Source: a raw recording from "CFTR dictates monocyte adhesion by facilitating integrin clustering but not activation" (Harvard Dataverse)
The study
The authors ask how CFTR, the channel mutated in cystic fibrosis, affects monocyte adhesion. Flow-chamber recordings were made on three days, with or without the chemokine CCL2 and with 0, 10 or 50 µM CFTR inhibitor. The paper describes a chamber coated with P-selectin and ICAM-1.

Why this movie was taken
It is one of many fields recorded to compare monocyte behaviour under flow between conditions. Here there is no CCL2 (inferred from the folder label) and 10 µM CFTR inhibitor (compound and timing not recorded). 'Rolling' names the assay, not what each cell does. Single-panel transmitted light with DIC-like relief, no fluorescence; integrins are not labelled. Dark bands at top and bottom appear to be channel walls. Flow is right to left (inferred from motion). 200 frames, 0.3 s apart, 0 to 59.7 s (every third raw frame; rate from the authors' sheets); 512 x 512 px, about 0.97 µm per pixel (inferred). No registration or shading correction. Cell source, shear stress and time since flow began are unknown; cell density differs between fields. No addition during the movie is recorded.

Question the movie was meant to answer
How do monocytes treated with 10 µM CFTR inhibitor, without CCL2, move along or stay on the coated surface under flow?

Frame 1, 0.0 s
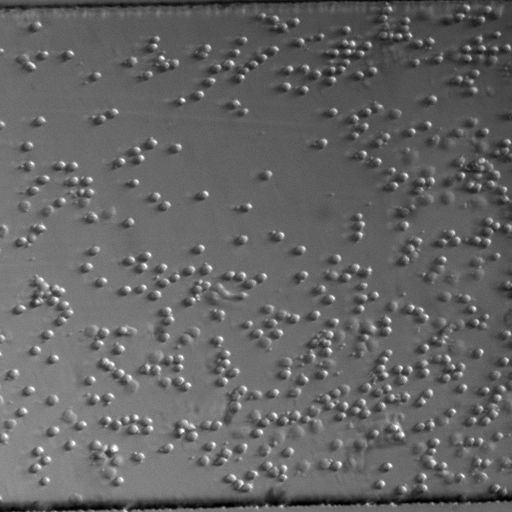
Monocytes lie on a coated wall that stands in for inflamed vessel lining. In blood vessels, PSGL-1 on monocyte microvilli forms brief bonds with P-selectin; as bonds break at the rear and form at the front, the cell rolls slowly under shear. Chemokine signalling, such as CCL2 through CCR2, normally shifts β2 integrins (LFA-1, Mac-1) to a high-affinity, clustered state that grips ICAM-1 and stops the cell. CFTR conducts chloride and bicarbonate. Work on cystic fibrosis monocytes reported poor agonist-dependent integrin activation (PMC8699441), while a later study of CFTR-deficient monocytes places the fault in integrin clustering, with activation normal (PMC13685610). Here CFTR is inhibited and no CCL2 is given, so the test is whether selectin tethering, with whatever basal integrin activity remains, lets cells roll, hold or let go.

Several hundred monocytes already lie at or near the wall, so accumulation began before recording. Most are smooth spheres roughly 10 µm across, with no obvious flattening or polarity, so widespread spreading has not occurred. Many sit in short chains and clusters, perhaps because bound cells capture passing ones, and they are denser upstream. Beside one mid-channel group, cells smear within a single exposure, so some are in fast flight. Other cells are blurred but not drawn out, and a still frame cannot say whether they are suspended or attached. It also cannot separate rolling from arrest, since both leave cells round; their displacement over the next seconds will.

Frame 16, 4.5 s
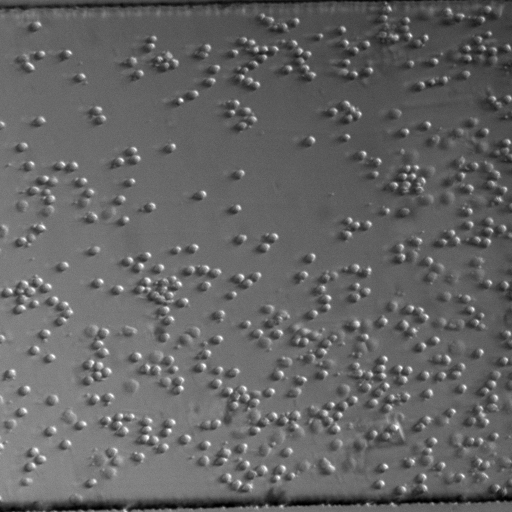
Most monocytes are holding, while a large minority shows selectin-type rolling. About six in ten of the cells that can be followed move slower than 0.3 µm/s, too little to see in 4.5 s. In the sparse middle of the channel, round isolated cells creep downstream in contact with the wall, at roughly 1 to 8 µm/s, while neighbours in the same flow stay put. That spread probably reflects how many P-selectin bonds each cell holds, and perhaps residual integrin grip on ICAM-1, though the movie cannot separate the two. CFTR inhibition without CCL2 has therefore not abolished holding over this interval.

Cluster growth here comes mainly from capture. The cells smeared at 0.0 s are a packed group by 0.3 s, stopped against bound cells at mid-channel; the group then slides about 30 µm over further held cells by 1.5 s and stays. Upstream, a few cells arrive quickly between about 1.5 and 2.4 s and pack onto cells already there. Slow rollers can add to such packs, and crowding could slow the followers, so clustered cells are poor evidence of arrest.

Many blurred cells stay fixed, so those are not in free suspension; they may be flattened and attached, or on another surface.

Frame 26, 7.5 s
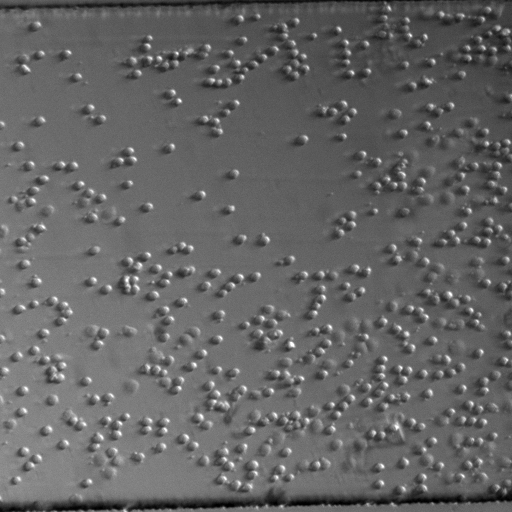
Monocyte clusters prove temporary: groups come loose and re-form downstream while many single cells keep their slow roll. One compact group downstream lurches about 40 µm, mostly in roughly a second, then halts again by about 6.6 s. The mid-channel pack thins out, a smaller tight knot now sits downstream of it, and the upstream rosette loosens into scattered cells. Nearby isolated monocytes range from almost no movement to about 2 µm/s.

This stop-and-go pattern probably means the group's few wall bonds failed together, then new selectin tethers, or contact with already held cells, caught it. Stacked cells stand higher in the flow and would feel more drag, so clustering may hasten release as well as slow followers, which my previous note did not allow for. Direct collisions by incoming cells could also knock groups free.

Round cells that barely move show that some holding persists under CFTR inhibition, but 3 s of stillness could be a pause between steps rather than integrin arrest.

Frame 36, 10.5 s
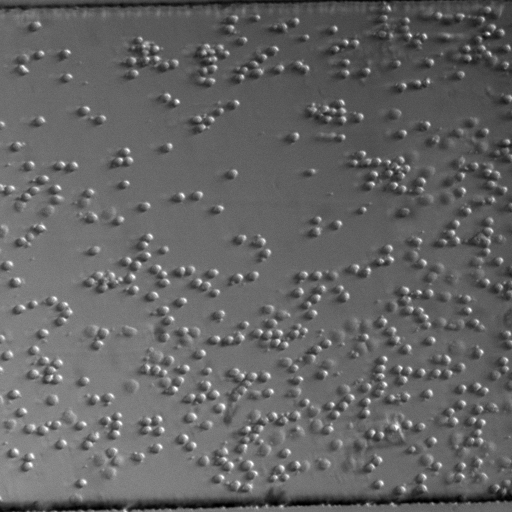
Monocytes again gather by cell-to-cell capture as well as by rolling on the wall. Near the upper part of the channel, a fast-flowing cell shows as a streak just upstream of a small held group at about 8.4 s; by 9.0 s the group has extra cells, and it ends larger. In other leukocyte systems, bound cells catch passing ones through L-selectin binding PSGL-1, which may be the route here, though slow rollers arriving from behind also add cells.

Stacked monocytes meanwhile come down onto the wall: the tight downstream knot opens within about 0.6 s into a loose single layer, probably because drag tips raised cells off their neighbours.

Isolated monocytes keep their spread of speeds, some fixed and others at 3–4 µm/s, while a group of four slides steadily about 25 µm and loosens. Several still single cells have now held since 4.5 s or earlier, so firm arrest under CFTR inhibition is more plausible, but strong selectin tethering remains possible.

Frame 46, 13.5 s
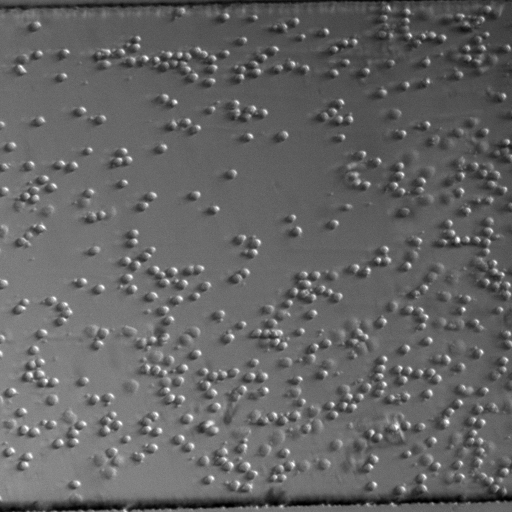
The clusters give way while many single monocytes keep their grip. A tight group of roughly eight cells in the downstream half blurs and slides about 30 µm by 11.4 s, then is gone by 12.0 s; unlike earlier groups, it is not re-caught in view. Two cells stay where it passed, one apparently shed from its tail, and they then creep slowly. Probably only its bottom cells were bonded, so drag on the whole stack overloaded a few P-selectin tethers.

Another group, in the upper channel, splits: about half holds while the rest advances about 80 µm in two lurches separated by a pause, consistent with tethers failing and re-forming. Nearer the wall, two packs spread downstream into one long chain.

Among sparse cells, two neighbours travel about 20 µm while a third moves about 4 µm, and another stays nearly fixed. Holding therefore still varies cell by cell under CFTR inhibition, though selectin or integrin support remains unresolved.

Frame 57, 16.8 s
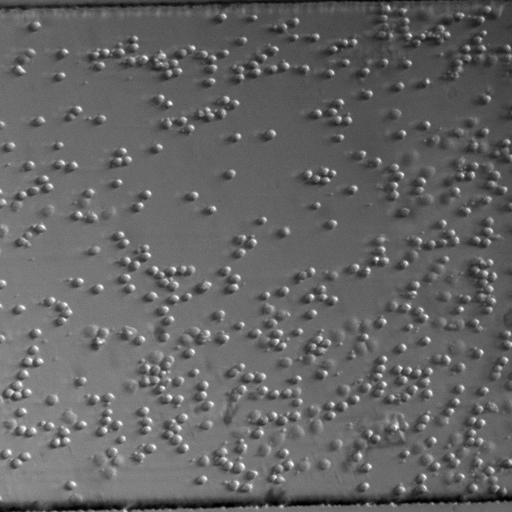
Released monocytes are now passed down the channel from one held cell to the next. At mid-channel, a stack of about ten cells is drawn out and opens between 14.1 and 15.0 s. A blurred, fast-moving clump then appears downstream of it at 15.6 s and lands against a slow pair by 16.2 s. By 16.8 s part of it appears to have moved on to the next cell. Slightly farther across the channel, a few cells leave another pack, pause beside a held cell, then settle next to a blurred, fixed one. Captors thus shorten each flight, probably by catching cells directly, although fresh P-selectin tethers would look the same.

Among sparse monocytes, several advance about 10–12 µm, and two small ones nearly 30 µm (around 9 µm/s, wider than my first range). A neighbour and a compact trio hardly move. Holding therefore persists unevenly under CFTR inhibition, and repeated capture means net accumulation need not report wall adhesion alone.

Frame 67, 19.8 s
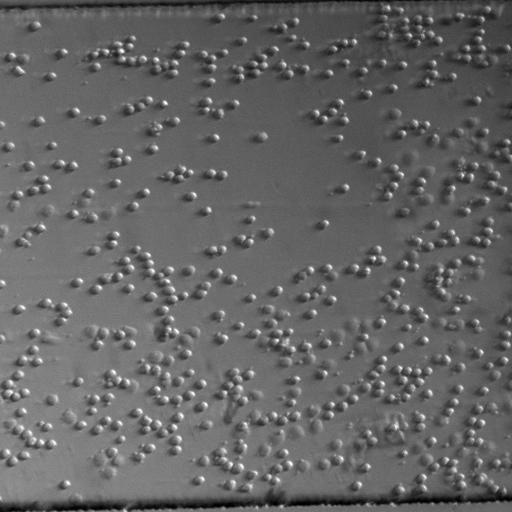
Secondary capture shows most clearly here: one wall-bound monocyte stops a whole flying cluster. In the sparse middle of the channel, a compact group of about six cells leaves the wall together, is a blurred streak by 17.4 s, and is stopped around a lone slow cell by 17.7 s, about 100 µm downstream. It pauses for at least 0.6 s. Most of it then creeps on another 30–40 µm, leaving a pair behind, probably the captor and one newcomer. The lone cell apparently withstood the impact, so its selectin or integrin bonds probably carried the extra drag for a moment.

Packs elsewhere behave alike: one in the upper channel sheds cells onto its downstream neighbours, and an upstream column slides about 40 µm and opens into an arc.

Scattered single monocytes still hold or roll at up to about 7 µm/s. Under CFTR inhibition, large jumps thus belong mainly to clusters, whose many cells probably share few wall bonds.

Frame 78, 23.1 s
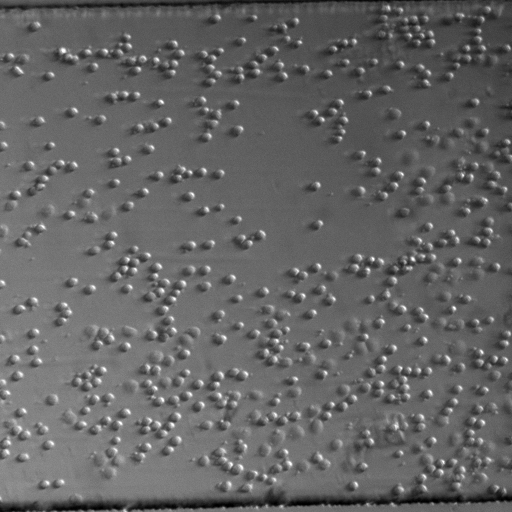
Monocytes are coming down from stacks into single layers, so more of them can probably bond the wall directly and share the drag. At mid-channel, two dense knots open within about 1.2 s into short chains, and the long chain nearby breaks as its upper cells roll together into a downstream pack. In the upper channel, a crowded group strings out about 40 µm until it reaches a lone held cell.

The upstream arc first tightens, then shifts some 30–40 µm after about 21 s and spreads along cells already there. Blurred cells remain where it sat, supporting their being attached rather than suspended.

Hand-to-hand capture continues on a smaller scale: three cells leave an upper-channel group, while the held group downstream gains one by 21.6 s, probably from them. The six-cell cluster caught earlier also loosens.

Sparse monocytes still range from nearly fixed to about 8 µm/s, so holding under CFTR inhibition remains uneven, with no general arrest.

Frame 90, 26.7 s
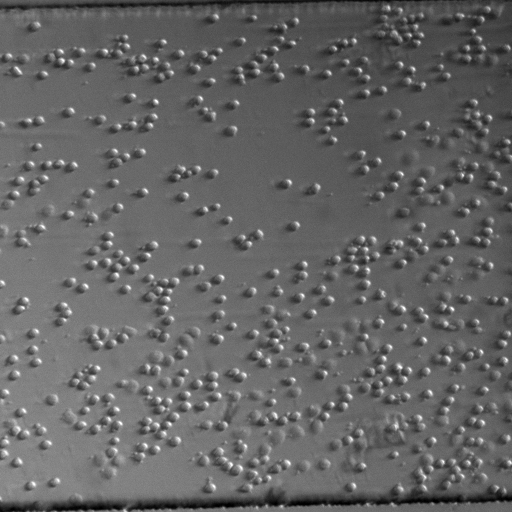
Monocytes keep cycling between stacking, release and recapture, with no drift toward general arrest. In the dense mid-channel, a pack slides roughly 45 µm, mostly between 24.9 and 25.5 s, and stops on the few cells already held downstream, forming a new knot of about ten. Farther downstream, another knot tightens briefly at 23.7 s, then opens into a loose single layer by 24.9 s. The same path can thus stack cells and unstack them, probably because drag keeps pulling raised cells over the bound ones.

New monocytes also keep arriving: a small cluster enters near the upstream edge by about 25.5 s and settles around a cell already there. In the upper channel a row of four breaks up, and a streak at 23.7 s shows a cell in free flight.

Among sparse monocytes, one rolls at about 6 µm/s and another at about 2 µm/s, while a compact trio stays fixed. Individual holding therefore persists under CFTR inhibition, its molecular basis still unresolved.

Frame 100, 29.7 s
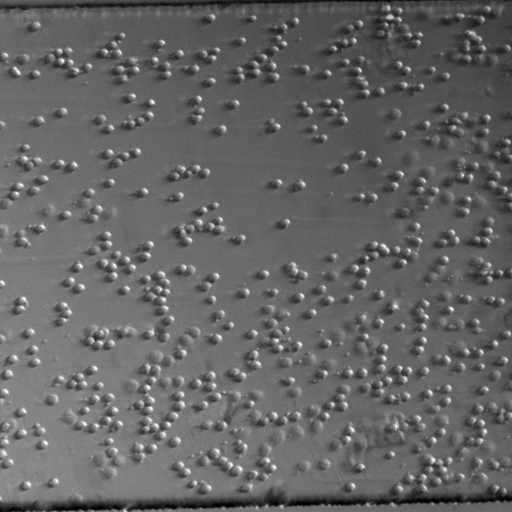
A single relay in the sparse middle now runs from release to capture, and it costs the captors their place. The ten-cell mid-channel knot from my last note gives way at 27.0 s: its outer cells streak off together and leave a short chain behind. At 27.3 s a flying cluster, almost certainly those cells, reaches a slow group of about four roughly 100 µm downstream, so it flew at a few hundred µm/s. One of those captors had kept its position since the recording began, and others had rolled in to join it. By 27.6 s they form a tight knot of roughly nine. Within 0.6 s most of the knot slides on some 20–25 µm, shedding a pair behind it about 10 µm downstream of the captors' old site, then slows and strings out against single cells already held downstream. The impact and added drag probably overloaded the few wall bonds of the first group, while contact with the next held cells, or new P-selectin tethers, slowed the slide.

The crowded pack in the upper channel also sheds cells downstream.

Nearby single monocytes roll at about 3–5 µm/s, whereas others stay fixed. A hold lasting 27 s makes a brief pause unlikely under CFTR inhibition, yet it ended at once under load, so it does not show irreversible integrin arrest.

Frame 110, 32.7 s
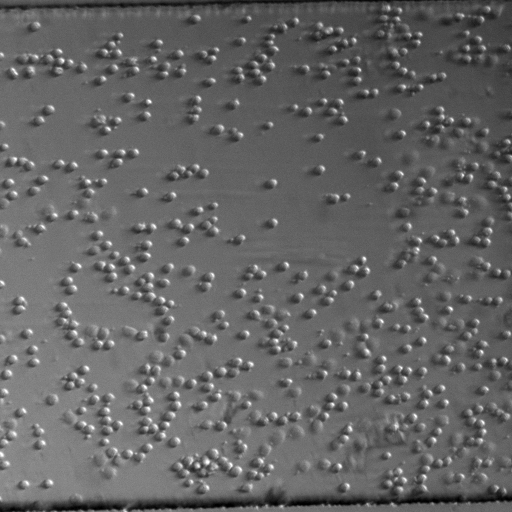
Captured monocyte clusters meet two different fates here, depending on how well their captors hold. Near the lower channel wall, a flying cluster streaks in at 30.6 s and by 31.2 s packs among a loose ring of bound cells, making a knot of roughly a dozen. Unlike the captors in my last note, most of these cells keep their places through 32.7 s, probably because more wall-bonded cells share the load.

Farther downstream, small arrivals stack on a held group by 30.3 s. The stack opens by 31.2 s, and the upper cells pass to the next held cells by 31.8 s. Two round cells and several blurred ones stay behind, strengthening the view that the blurred cells are attached.

Release continues too: an upstream mid-channel row loses several cells after 32.1 s, and streaks appear just downstream of it.

Sparse monocytes range from fixed to about 7 µm/s, and one appears to break away within 0.6 s, so sudden loss under CFTR inhibition is not confined to clusters.

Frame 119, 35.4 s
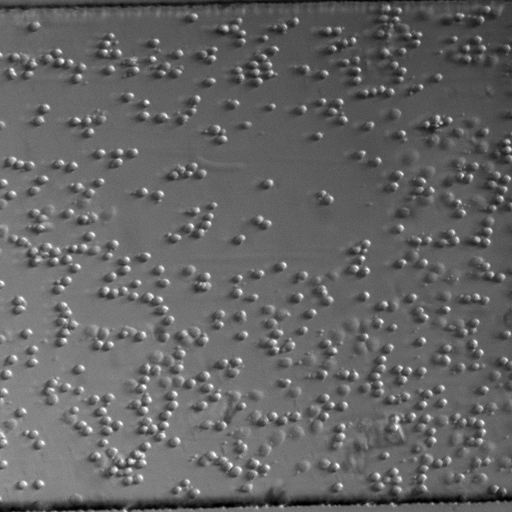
Monocyte stacks peel off while the cells beneath keep their grip. The knot near the lower wall, which I described as well held, blurs at 33.0 s. By 33.6 s its upper cells are packed on the next bound chain; the knot ends about 70 µm downstream and begins to open. Several original captors remain, so load sharing probably secures wall-bonded cells, but not those held only by cell-to-cell contact.

At mid-channel, a blurred pack lands on a held row at 33.0 s. It is probably the group released from the upstream row just before 32.7 s, which would have flown about 250 µm in roughly 0.6 s without stopping on the sparse wall between. That is more than a hundred times a typical rolling speed here, a measure of how strongly wall bonds brake a cell. The pack then advances about 60 µm in steps and spreads into a row along held cells. A small group leaves one cell behind and slides about 20 µm until it stops against a fixed, blurred cell, further evidence that these cells are attached and can act as captors.

One lone monocyte, nearly still at first, rolls about 25 µm from 33.6 to 34.8 s, then is gone by 35.4 s, with a streak downstream on its path. Its last tethers probably failed. Neighbours range from fixed to about 5 µm/s, so stillness under CFTR inhibition can be reversible.

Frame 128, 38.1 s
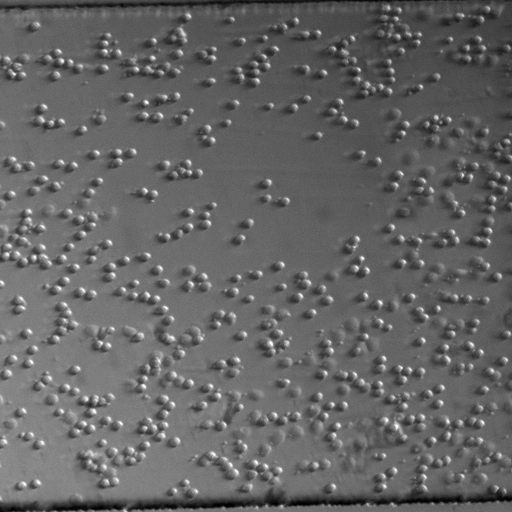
Slow rolling can turn into sudden release, followed at once by recapture. In the sparse middle, a small group of about three, which had been creeping at roughly 3 µm/s, slips about 40 µm by 36.0 s, then stops beside a lone cell that hardly moves and loosens there. The jump began from rolling, not from firm arrest. Under CFTR inhibition, too few P-selectin tethers shared among the group could explain it; a knock from a passing cell is also possible.

Lower down, a standing column of monocytes keeps its place until 37.2 s. Part of it then peels away and, by 38.1 s, has packed onto cells already held some 45 µm downstream, which suggests that losing one cell's support can unload its neighbours. Near the lower wall, the knot tightens, then splits, with several cells staying while the rest slide about 30 µm.

In the upper channel, a small group creeps, streaks at 37.8 s, and is sharp again by 38.1 s, perhaps re-tethered. Single cells still range from fixed to about 6 µm/s.

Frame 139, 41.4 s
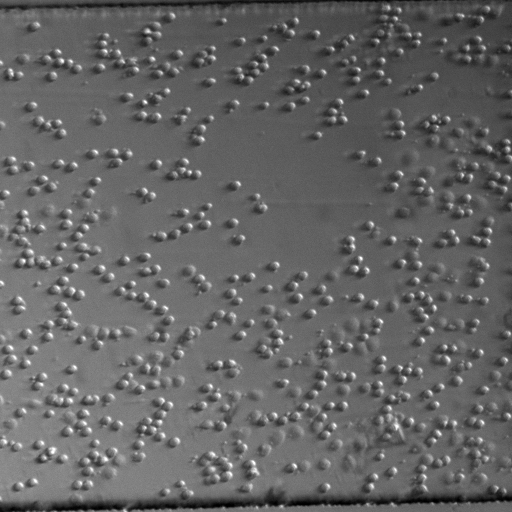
Monocytes now trade places along the wall: a site empties and is refilled by other cells within about a second, so steady occupancy hides turnover. Near the lower wall, a tight knot of about six cells slides some 30 µm, mostly between 38.7 and 39.3 s, and stops downstream. The pack just upstream then follows a similar distance, knots up at the vacated site by 39.6 s, and opens there by 41.4 s. Its departure exposes fixed, blurred cells, probably low-lying attached cells that help stop passing groups. The first knot shrinks late, so some cells have probably moved on.

In the upper channel, the curved chain breaks. Its lower cells travel roughly 65 µm downstream in a group while several others remain.

In the sparse middle, one lone monocyte rolls at about 6 µm/s, others at about 5 µm/s, and a nearby cell hardly moves. Individual holding thus remains uneven under CFTR inhibition, so a simple count of cells present would overstate how firmly each one holds.

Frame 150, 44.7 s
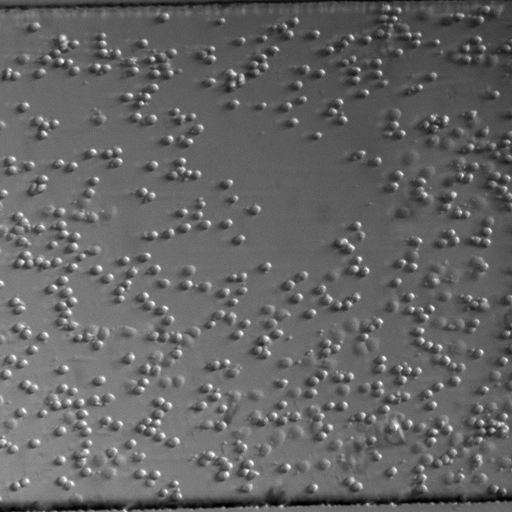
Cell-to-cell holds look brief here, while the bonds of the captor cells outlast them. In the upper channel, a group of about four monocytes slides some 30 µm onto a short held column by 42.0 s and stays packed there for just over a second. It then blurs, streaks past at 44.1 s, and stops on the next held cells about 50 µm farther on by 44.7 s. The column's cells keep their places, so contacts between cells, or the newcomers' few tethers, probably failed before the captors' wall bonds did.

Near the lower wall, a tight clump downstream opens into a loose row by 43.2 s, yet most of it is gone by 44.7 s. This weakens my suggestion that spreading into one layer secures cells: new wall tethers may be too few or too short-lived. Upstream, a pack of about ten forms around two or three cells, so resupply continues.

Among sparse monocytes, one rolls at nearly 7 µm/s, others at about 2 µm/s, and several stay fixed under CFTR inhibition.

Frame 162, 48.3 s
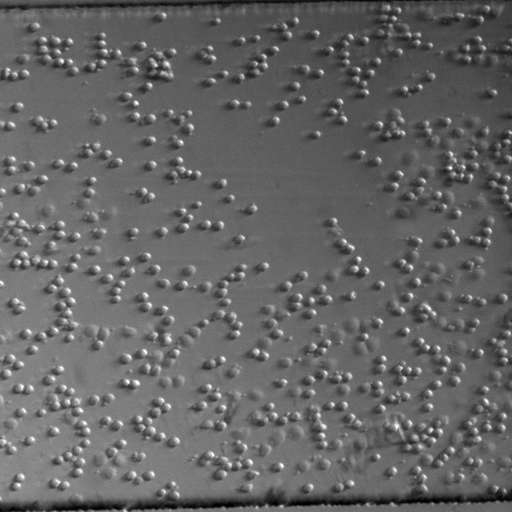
Monocytes are relayed along the wall at several sites, and each relay ends on cells that keep their own bonds. Near the lower wall, the upstream pack of about ten tightens by 45.3 s, strings out along held cells at 46.5–47.1 s, then knots farther on at 47.7 s and starts to open, some 60 µm downstream. Tightening before the slide suggests its leading cells still held while drag pushed the rear cells onto them. Two smaller knots nearer mid-channel and in the upper channel are likewise strung out onto held groups about 40–50 µm downstream. The four-cell upper-channel group soon leaves its latest captors too, and probably feeds the tight knot now farther downstream.

In the sparse middle, one monocyte rolls at about 7 µm/s and others at 4–5 µm/s, while neighbours barely move, so individual holding persists under CFTR inhibition. A pale cell appears to travel beside the fastest roller, so blur does not always mark a firmly attached cell, as I had implied.

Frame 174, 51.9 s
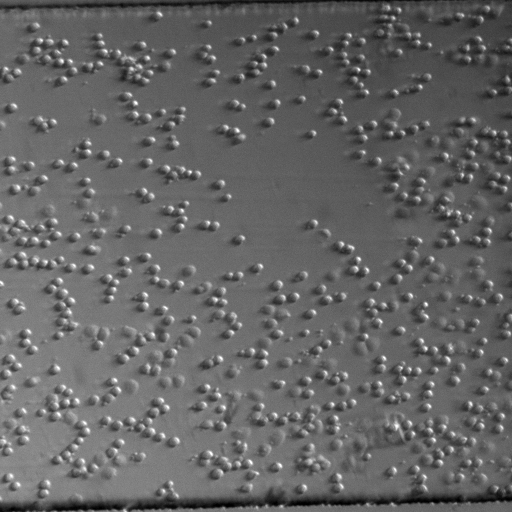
Monocyte clusters travel as one body yet slide in steps, which fits a few shared tethers failing and re-forming repeatedly. Near the lower wall, a tight knot of about six to eight leaves the crowded pack I last described, jumps about 45 µm by 48.9 s, and pauses. It then slips 20–30 µm twice, each time between pauses, ending roughly 100 µm downstream while still compact. Passing over held cells does not open it, so cohesion between its cells probably exceeds its grip on the wall. The site it left keeps several cells and is partly refilled.

Two other knots, at mid-channel and in the upper channel, loosen over held cells instead. In the sparse middle, a flying group of about four is caught beside a lone slow cell by 50.7 s, then creeps past it.

One lone monocyte rolls at about 5 µm/s, another disappears, and a third stays fixed under CFTR inhibition. The pale cell near the roller also advances about 10 µm, confirming that some blurred cells move.

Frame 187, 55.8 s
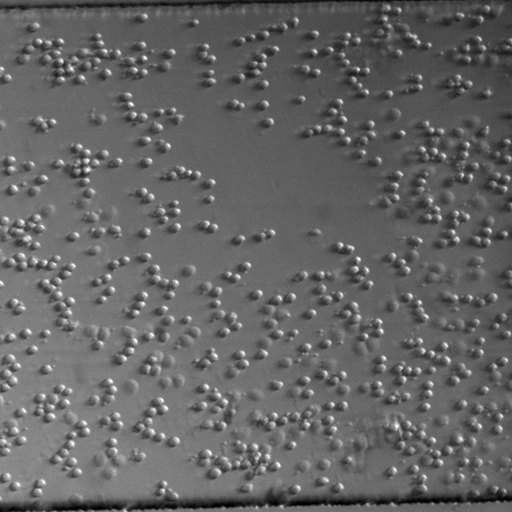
Cell-free stretches of wall rarely stop a flying monocyte cluster, which strengthens the case for captor cells. Upstream of the bare mid-channel gap, a stack knots up by 53.1 s and loses cells. Probably these same cells streak past the gap at 54.0 s, then pack beside a held row by 54.6 s, more than 200 µm downstream. They smear loose again at 55.2 s and join held cells about 60 µm farther on by 55.8 s. If P-selectin coats the gap evenly, the clusters probably travel too fast or too high to tether there.

Elsewhere, an upper-channel pack strings out along held cells and knots again about 70 µm downstream. Near the lower wall, the compact knot slides roughly 50 µm onto a held group.

In the gap, a lone monocyte gains a partner by 53.1 s; the pair then turns about itself and averages roughly 10 µm/s. Other singles roll at 3–4 µm/s, while a few stay fixed under CFTR inhibition.

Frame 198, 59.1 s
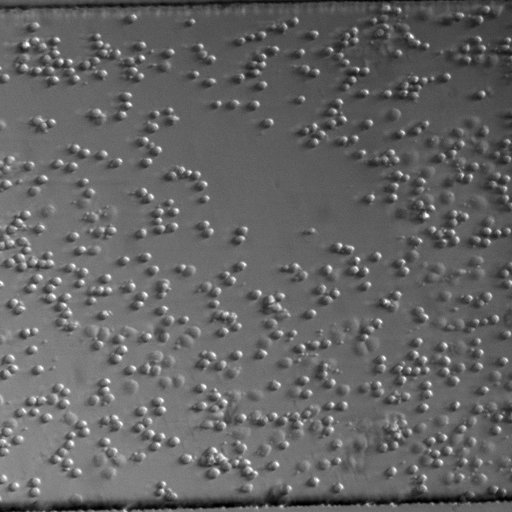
Monocytes end the recording still rolling, holding and being relayed, with no shift toward general arrest: about 63% of the cells that can be followed hold below 0.3 µm/s, against 58% in the first seconds. Net accumulation is nevertheless real, because the downstream third of the field now carries about 60% more sharp cells than at the start, while the crowded upstream third has hardly changed. Relayed cells probably supply that gain.

In the upper channel, a compact group of about six cells slides some 45 µm by about 57.0 s and packs onto a few held cells, where it stays through 59.1 s. The tight downstream knot, by contrast, comes off its site and strings out along the next cells, leaving several behind. At mid-channel, a loose row gathers into a tight knot around 58.5 s. Near the lower wall, a pack also tightens, then lurches downstream, probably as drag overloads its few wall bonds.

Among sparse monocytes, several stay fixed while others roll at about 2–3 µm/s. A pair in the gap reaches a slow cell, but only two of the three remain there.

Most sharp cells are still round after a minute. Thus CFTR inhibition without CCL2 leaves uneven, reversible holding here; whether inhibition weakened it requires the untreated fields.

